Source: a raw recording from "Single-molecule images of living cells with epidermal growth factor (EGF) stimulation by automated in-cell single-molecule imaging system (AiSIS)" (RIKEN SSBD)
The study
In that paper, serum-starved CHO-K1 (Chinese hamster ovary) cells expressing human EGFR-GFP were found, focused and imaged automatically, and a robot added EGF or mock solution. The deposit holds one short movie per well from the inner 60 wells of a 96-well plate, apparently imaged in sequence on one day; 33 are available here.

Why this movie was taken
It is one field from one well of that automated series, not chosen for any event. Grey is EGFR-GFP in the basal plasma membrane, by TIRF with 488 nm light; a spot can be one receptor, a cluster or unresolved neighbours. EGF dose or mock is unknown. The file-name tag 'AD' may mean after solution was added; the delay is unknown and no addition is recorded. 100 consecutive frames, 33 ms apart, 0 to 3.3 s; 512 x 512 pixels, 0.072 µm per pixel (37 µm across). Scaled to 8 bits (bright spots may be clipped; brightness not comparable between movies), lightly smoothed, fixed contrast, no time binning, no photobleaching correction.

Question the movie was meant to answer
How are EGFR-GFP spots distributed on the basal membrane, and how do their positions and brightness behave over 3.3 s?

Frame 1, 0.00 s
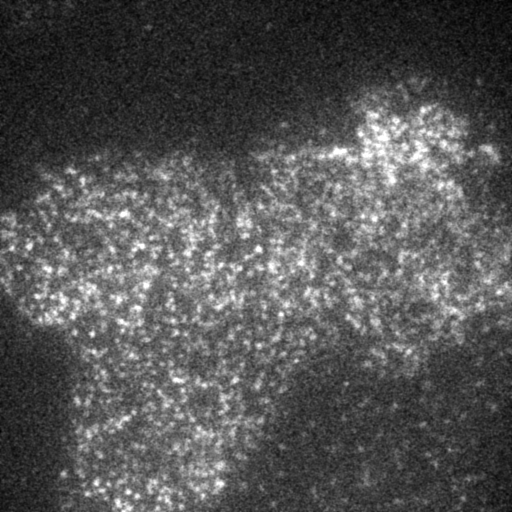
EGFR is a single-pass receptor tyrosine kinase that diffuses in the plasma membrane as monomers and some pre-formed dimers. From other work, EGF binding favours dimers, whose kinases phosphorylate each other's tails. Adaptors such as Grb2 then dock there, and the receptors slow down, cluster and enter clathrin-coated pits. CHO-K1 cells have little or no EGFR of their own, so the human EGFR-GFP supplies nearly all of it. This recording probes how receptors are spread over the attached membrane and how far they move and change in brightness within 3.3 s.

At the start, the receptors crowd the basal membrane of a broad, lobed footprint, probably two or more touching cells, although no clear border separates them. Spots of unequal brightness sit on a diffuse haze, consistent with a mix of single receptors, small clusters and unresolved neighbours. Receptor signal is strongest in a lobe at one outer margin, where membrane may be ruffled, overlapped or pressed closer to the glass, so this need not mean more receptors per area. Beside the footprint, a dim area holds sparse faint spots, perhaps a cell expressing little receptor or material on the glass. One frame cannot show mobility, and the pattern alone does not reveal whether EGF is bound.

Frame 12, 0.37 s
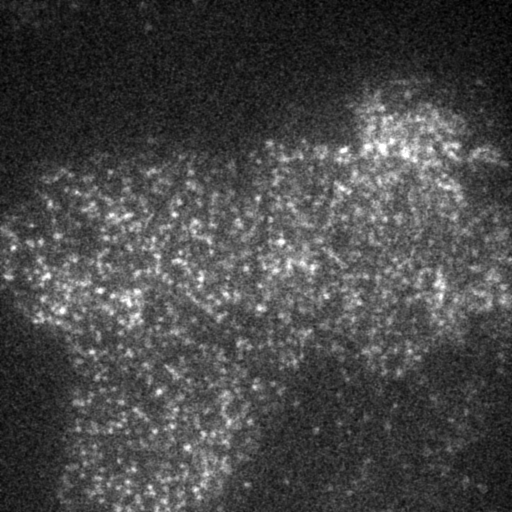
The receptors are reshuffling within the basal membrane while the cells hold still. Over 0.37 s most of the fine pattern of EGFR-GFP spots is redrawn, and only about one bright spot in five still has a bright spot within 0.2 µm, yet the footprint keeps its outline, so the change lies in the receptors rather than in cell movement. Lateral diffusion probably accounts for much of it: at about 0.1 µm²/s, as measured for EGFR-eGFP in resting CHO cells [PMC6650801], a receptor would wander roughly 0.4 µm in this time, a large part of the 0.6 to 0.7 µm between neighbouring spots. Crowding therefore prevents matching most spots by eye, and blinking or chance overlap also alters them.

Coarser differences outlast the spots. The lobe at the outer margin stays receptor-rich, as do a small patch in the opposite part of the footprint and a patch about 2 µm wide near its middle, which already ranks among the densest areas outside the lobe. Membrane shape, contact with the glass or local confinement probably persists there while individual receptors move. The footprint has also dimmed by about a sixth and its spots stand out more separately, which fits GFP bleaching; endocytosis would be too slow to explain it. Neither change reveals whether EGF is bound.

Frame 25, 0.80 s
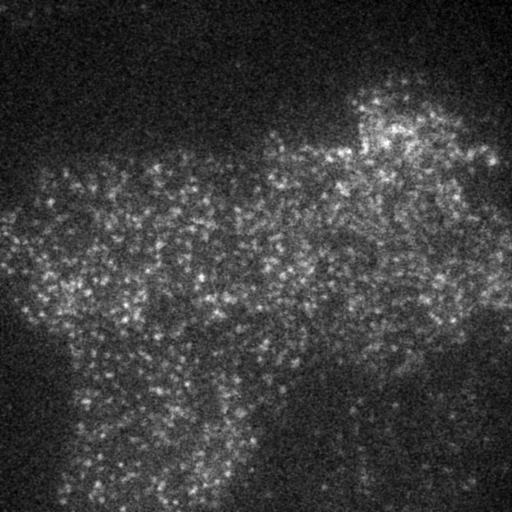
The receptors keep exchanging places, but some local arrangements last longer than free mixing would predict. Most EGFR-GFP spots have again been redrawn. Yet a compact receptor-rich patch in the broad lobe opposite the bright one holds its place throughout, and from about 0.43 s a short row of spots beside it stays recognisable to 0.80 s. The row runs along the edge of a receptor-poor zone, so receptors there may be slowed by cortical actin or held in clathrin-coated areas, or the row may trace a membrane fold or cell border. New receptors replacing departing ones at a favoured site would look similar.

One bright spot near the row stays put from about 0.67 to 0.80 s, consistent with a slow receptor or small cluster, though brightness alone cannot count its molecules.

The cell margins are stationary and the footprint fades a little further, probably through continued bleaching. Slow and mobile EGFR can coexist with or without ligand.

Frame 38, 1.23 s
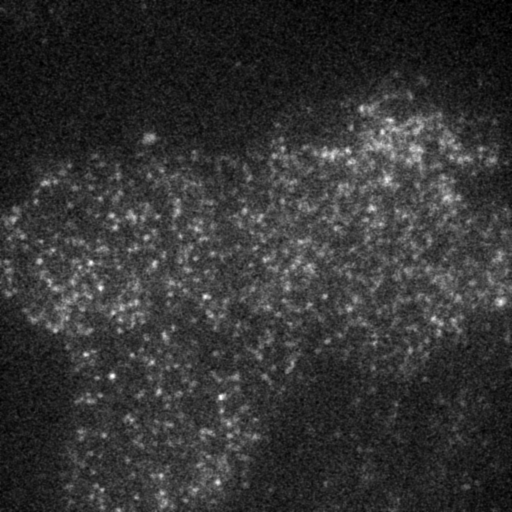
Receptor signal in the bright outer lobe is rearranged on a scale of micrometres, while the rest of the footprint mostly shows spot-by-spot exchange. At 0.80 s the lobe has a steep side and a bright curved band of EGFR-GFP. Both fade between about 0.93 and 1.10 s, leaving a softer side and a thin arc of receptors farther out. The lobe's margin stays within about 0.3 µm over most of its height and gives way clearly only for a moment near 1.07 s, so this is not a retraction. A ruffle whose folds shift in height within the evanescent field would produce it, but exchange of crowded receptors together with bleaching could contribute.

Just outside the opposite stretch of the same margin, a diffuse patch emerges from about 1.00 s and brightens by 1.23 s. It is broader than most spots, so it may be a protrusion or vesicle nearing the glass, but drifting material is also possible.

Elsewhere the spots keep reshuffling. A short band beside the lobe persists throughout, whereas the row bordering the receptor-poor zone has thinned, arguing against a fixed structure there. One bright spot in the lower lobe stays put from at least 1.10 s, consistent with a slow receptor or cluster.

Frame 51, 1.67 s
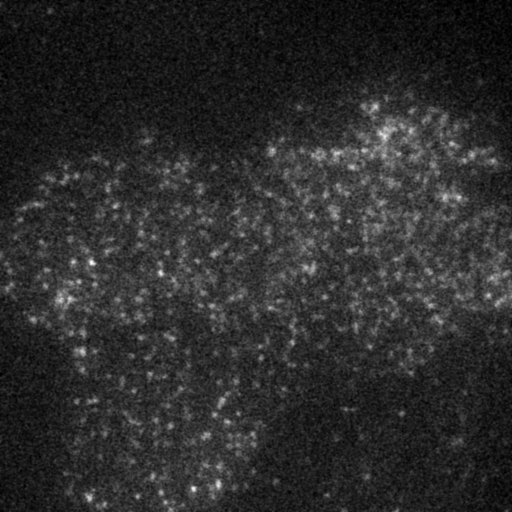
A small, nearly immobile group of receptors now stands out against neighbours that keep mixing. In the broad lobe opposite the ruffled one, an EGFR-GFP spot holds the same place from 1.23 to 1.67 s, within about 0.15 µm, whereas a receptor diffusing at the rate assumed earlier would wander about 0.4 µm. It is lost around 1.33 to 1.37 s and is bright again from 1.50 s, which fits blinking or receptors joining and leaving a confined site, such as a clathrin-coated area or actin-bounded pocket. By contrast, a bright spot near the top of the lower lobe vanishes between 1.30 and 1.37 s, consistent with bleaching or departure.

The patch outside the margin dims after 1.30 s but never disappears: it stays well above the bare glass beside it and is brightening again by 1.67 s. It therefore looks like something that remains near the membrane edge and moves within the evanescent field, rather than a passing visitor. The ruffled lobe keeps shifting: its outer arc thins while a receptor-rich focus forms behind it. The short band beside it persists.

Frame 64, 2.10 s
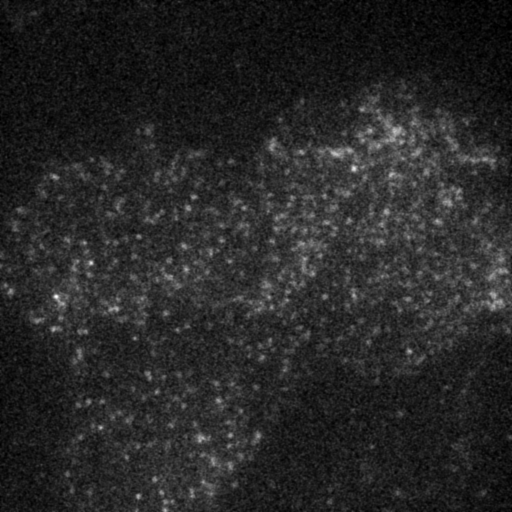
A boundary emerges within the crowded footprint while most receptors keep mixing. Between about 1.87 and 2.03 s a strip of membrane in the middle of the footprint holds its EGFR-GFP signal while the area facing the right-hand lobe keeps fading about as the whole footprint does. The contrast rises from about 1.2-fold to 1.4-fold, drawing a slanting edge several micrometres long that is still there at 2.10 s. The strip runs through the receptor-rich patch present since the start, so the edge sharpens an older difference. Within it a compact group of receptors, bright since about 1.6 s, is clearest at 1.80 to 1.90 s and then loosens. Free diffusion would blur such an edge. More probably, membrane in the strip settles closer to the glass at a fold, or where two cells meet or overlap, or receptors are held there. It could be the missing cell border, though one edge does not prove it.

Two small receptor groups resist the mixing. The left lobe's spot is still in place after almost 0.9 s, and another beneath the short band holds its position from about 1.80 s, favouring local trapping.

The small patch just outside the left lobe's margin is bright from about 1.77 to 1.97 s and then dims without vanishing. It lies within about 0.4 µm of its earlier position, so a tethered protrusion bobbing near the glass is likelier than drifting material.

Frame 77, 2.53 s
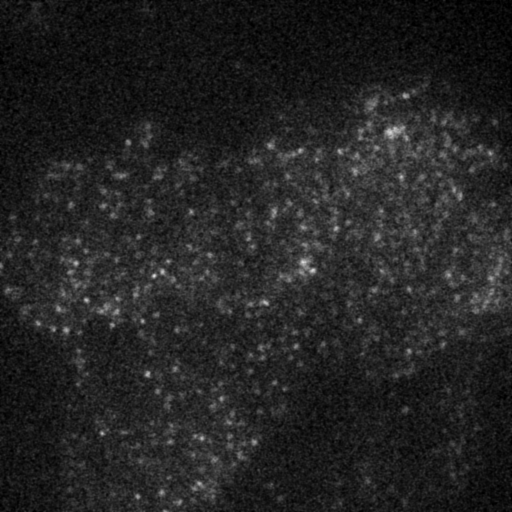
A receptor-rich site on the slanting edge gathers again while receptors elsewhere keep mixing. About midway along the edge, where a compact group had loosened by 2.10 s, EGFR-GFP regains a bright core by about 2.23 s and is still a tight group of spots at 2.53 s. Its signal rises by roughly a quarter while the whole footprint fades, so receptors or membrane must have entered the evanescent field there; slower bleaching would not suffice. A separate bright spot marks the lower end of the edge from about 2.20 s. Local capture of a few receptors could produce this. Free diffusion would carry receptors only about 0.3 µm in 0.2 s, so membrane dipping toward the glass at a fold or cell contact may also contribute. It need not be ligand-driven clustering.

The ruffled lobe is reorganising again: its receptor signal narrows to a central focus, with a smaller patch nearer the rim from about 2.40 s. The short band beside it breaks into separate spots by 2.33 s but remains a line of receptors, and the spot beneath it dims. The left lobe's trapped spot is bright until about 2.13 s and gone by 2.20 s, an abrupt loss that suits bleaching or departure.

The patch outside that lobe's margin stays put throughout, favouring a tethered protrusion.

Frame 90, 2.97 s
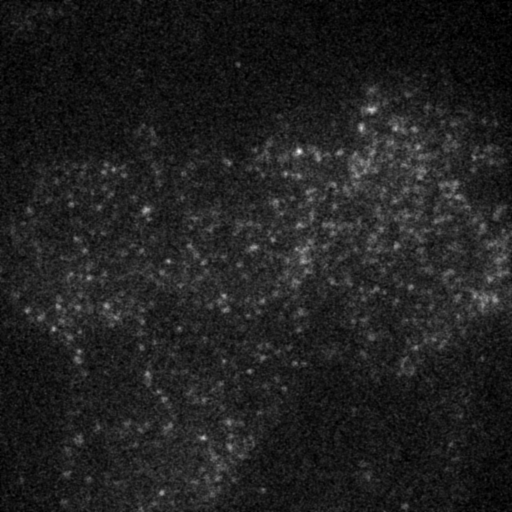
The receptor-rich sites change quickly while membrane-scale features remain. On the slanting edge, the compact EGFR-GFP core loosens from about 2.67 s and is faint by 2.83 s, but the strip around it stays about 1.4 times as bright as the area beside it throughout, and at 2.97 s a looser line of receptors runs along that stretch. The brief core does not rule out a coated pit: pits last about a minute in other cells [PMC2731173], but single EGFRs stay immobile for only about one second and can leave [PMC4648588]. Short-lived trapping, in a pit or elsewhere, or membrane shifting in height would both fit, and the strip's persistence favours an underlying fold or contact.

In the ruffled lobe, the central focus fades by about 2.83 s while two small receptor groups near the rim, on the side toward the left lobe, remain distinct, consistent with continued fold movement. The protrusion-like patch outside the left lobe brightens again near 2.73 s, then dims in place, as tethered membrane would.

Receptors also line the concave margin joining the left and lower lobes, most clearly near 2.83 s, perhaps where membrane curves or adheres. One lower-lobe spot holds its place throughout, suggesting slow or confined receptors, but not their EGF state.

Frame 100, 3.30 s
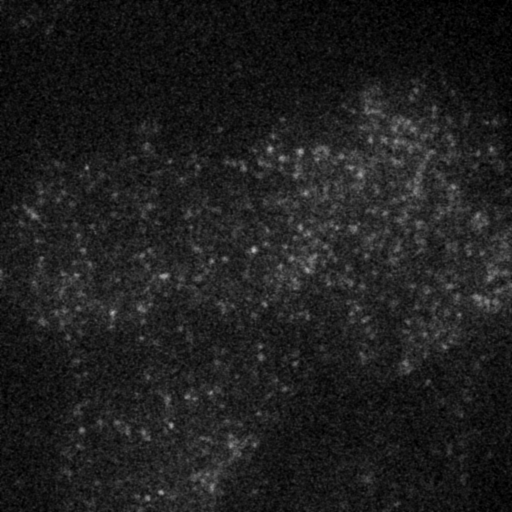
The site on the slanting edge captures or reveals receptors again while most of its surroundings keep mixing. A compact EGFR-GFP core returns there by 3.03 s, within about 0.5 µm of the earlier ones, with a short row of spots reaching toward the receptor-poor gap. Both weaken after about 3.13 s, leaving a loose patch by 3.30 s. This third gathering at one place favours a lasting fold, contact or trap that fills intermittently.

Beside the ruffled lobe, receptors still mark the short band as a row of spots: its occupants change, but the site persists. The lobe's two rim groups fade, and a thin line of receptors is clear deeper inside at 3.30 s, possibly a new fold. Receptors lining the concave margin also thin out by about 3.20 s.

One spot near the footprint's centre flickers but keeps its place, suggesting local confinement. Over 3.3 s, mobile receptors thus coexist with slow groups on a partly moving membrane, with bleaching adding gradual dimming. None of this identifies EGF or mock.

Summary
EGFR-GFP diffuses in the basal membrane, so receptors exchange places while the membrane sets where they are easily seen or delayed. In other work, EGF favours receptor dimers, phosphorylation, adaptor binding and slowing; none of these steps is identified here. At 0 s, receptors crowd a broad, lobed footprint, with their strongest signal in one marginal lobe. By 0.37 s most spots are redrawn while the overall footprint holds, as expected if many receptors are mobile. A few groups resist mixing, notably a left-lobe spot that holds its place from 1.23 s to about 2.13 s, with one short dark gap. The bright lobe is reorganised from about 0.93 s onward, possibly by shifting folds, while its margin barely moves. A patch near the footprint's middle is receptor-rich from the start; a slanting edge sharpens through it at about 1.87 to 2.03 s, and a compact core gathers there near 1.6 to 1.9 s, 2.2 to 2.6 s and 3.0 to 3.1 s. By 3.30 s the receptor signal has fallen to about a quarter to a third of its start, mainly through probable GFP bleaching. Endocytosis would be too slow to explain most of this loss.

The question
Partly answered. The distribution is clear: receptors form dense, uneven spots over a haze, enriched in the marginal lobe and the short band beside it (0.00 and 0.80 s). Position changes are clear as a population: after 0.37 s only about one bright spot in five has a bright spot within 0.2 µm, against about 3% by chance, while a minority stay put, as in the left lobe from 1.23 to 1.67 s. The speed of mixing is compatible with the 0.1 µm²/s reported for EGFR-eGFP in CHO cells [PMC6650801], but crowding prevents reliable tracking, so diffusion rates and fractions are not established. Brightness falls overall from 0.00 to 3.30 s, and some spots flicker or vanish (1.30 to 1.37 s). Consecutive frames share part of their noise, so events shorter than about 0.07 s are blurred, and spot intensity cannot separate monomers, dimers and overlaps. EGF or mock cannot be inferred.

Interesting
1. The slanting edge gains a compact receptor core three times (1.6 to 1.9 s, 2.2 to 2.6 s and 3.0 to 3.1 s), in a patch that was receptor-rich from the start. In the second, signal rises by about a quarter while the footprint fades. It may be a reusable trap, a fold or a cell contact. The recurrence is fairly certain, its cause is not. Image a membrane dye and clathrin alongside EGFR: only a trap should enrich EGFR relative to the dye.

2. A patch just outside the left lobe appears at about 1.0 s and stays to the end, brightening near 1.27, 1.8 to 1.97, 2.27 and 2.75 s at about the same place. It may be a tethered filopodium or retraction fibre moving in the evanescent field. Moderate confidence. Test with a membrane dye, an actin marker and variable-angle TIRF.

3. The left and lower lobes lose slightly more signal than the right side (about 75% against 69%, 0.00 versus 3.30 s). Lit membrane on the right may be resupplied by unbleached receptors, or illumination may be uneven. Low confidence. Map illumination on a uniform dye, vary laser power, and compare local recovery after photobleaching.

